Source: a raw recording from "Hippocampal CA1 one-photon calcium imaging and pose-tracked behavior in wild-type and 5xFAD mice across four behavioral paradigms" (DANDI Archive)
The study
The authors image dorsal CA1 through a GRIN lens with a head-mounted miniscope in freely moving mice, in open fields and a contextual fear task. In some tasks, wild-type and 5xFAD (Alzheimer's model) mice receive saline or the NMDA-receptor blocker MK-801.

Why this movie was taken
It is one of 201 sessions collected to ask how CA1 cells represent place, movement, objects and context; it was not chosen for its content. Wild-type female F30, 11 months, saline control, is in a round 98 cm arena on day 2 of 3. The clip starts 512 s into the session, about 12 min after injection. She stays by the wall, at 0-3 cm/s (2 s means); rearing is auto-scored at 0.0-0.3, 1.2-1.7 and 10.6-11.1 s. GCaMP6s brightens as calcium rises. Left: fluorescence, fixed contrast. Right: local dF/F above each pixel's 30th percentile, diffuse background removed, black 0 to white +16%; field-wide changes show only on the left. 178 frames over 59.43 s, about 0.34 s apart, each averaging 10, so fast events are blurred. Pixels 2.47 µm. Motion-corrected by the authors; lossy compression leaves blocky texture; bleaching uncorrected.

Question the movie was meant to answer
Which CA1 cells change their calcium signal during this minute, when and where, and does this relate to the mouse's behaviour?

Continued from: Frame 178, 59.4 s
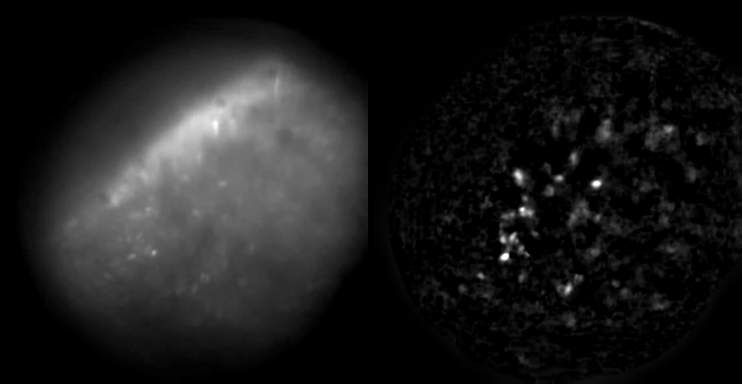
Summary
Dorsal CA1 cells fire in bursts under CA3 and entorhinal drive and local inhibition. Each burst loads calcium that GCaMP6s reports for seconds; here a typical transient halves in about 2-3 s. Over this minute a sparse active set kept changing although the mouse barely moved, and many of the same cells returned.

The clip opens in a raised state. Raw fluorescence rises about 6% across the field by 1 s, with some twenty sites brightening together, and falls to a plateau by 7-8 s. A large body, bright at 0 s, declines slowly from about 3 s. Later, cells mostly fire in staggered order, with smaller field-wide rises peaking near 34, 41-42 and 50 s. Single strong bursts stand out at 27.5 and 33.6 s. The edge cell fires from 33.6 s, peaks in raw fluorescence at 40-41 s, then declines. The small-cell cluster is repeatedly active, with its leading member changing, through 59.4 s. Focus is mostly stable; detail softens at the start and near 49-50 s.

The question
Partly. The movie shows which cells changed and when. Several fired more than once at the same place: a cell across from the large body at 4.4, 20.1 and 33.6 s; a compact cell farther across at about 8, 20, 25 and 46 s; the upper member of a pair at 4.0, 11.1, 22.2 and 34.3 s, its lower partner at 1.7, 12.8 and 44.4 s; and the cell at the top of the beaded chain at 12.8, 17, 55 and 59 s.

The link to behaviour is weak. Different members of the pair rose near the second and third rears, the upper one also fired without a rear, and activity kept changing for 48 s after the third. Field-wide brightness tends to be higher in the faster 2 s bins (rank correlation about 0.4), but the range is only 0-3 cm/s, and a saline mouse that hardly moved shows swings almost as large. In other work, most CA1 cells' calcium signals depend on mobility or location in an open field (PMC9744181); position is not available here. Bleaching limits comparing early and late levels.

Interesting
1. The same cells returned after 10-20 s. Of the sites that visibly switched on, nearly half did so at least twice, and a trio active at 8-10 s was active together again at 46-47 s. This could reflect place firing where she lingers, internal reactivation, or simply excitable cells. I am confident of the returns, not of coordination. Test across the session with position, shuffled timing and ripple recording.

2. The whole field brightened and dimmed by up to 17% over seconds. Collective activity in neuropil and deeper cells is likely, since in-focus cells rise with it and the later rises are patchy; in striatum such background tracks collective firing (PMC6338468). Illumination or blood flow could contribute. Test with a calcium-independent reference channel.

3. Activation length varied. The edge cell stayed above half its peak for about 13 s, against a typical 2-3 s half-decay elsewhere, and its raw signal stepped up again at 37.3 and 40.3 s, so repeated firing is likely. Test with spike inference and cell-type labelling.

4. Beaded rows were not lit all at once: their parts switched on over 1-4 s (8-13, 24-25 and 29-31 s). Neighbouring cells or separate segments are likelier than single neurites. Test with two-photon stacks.

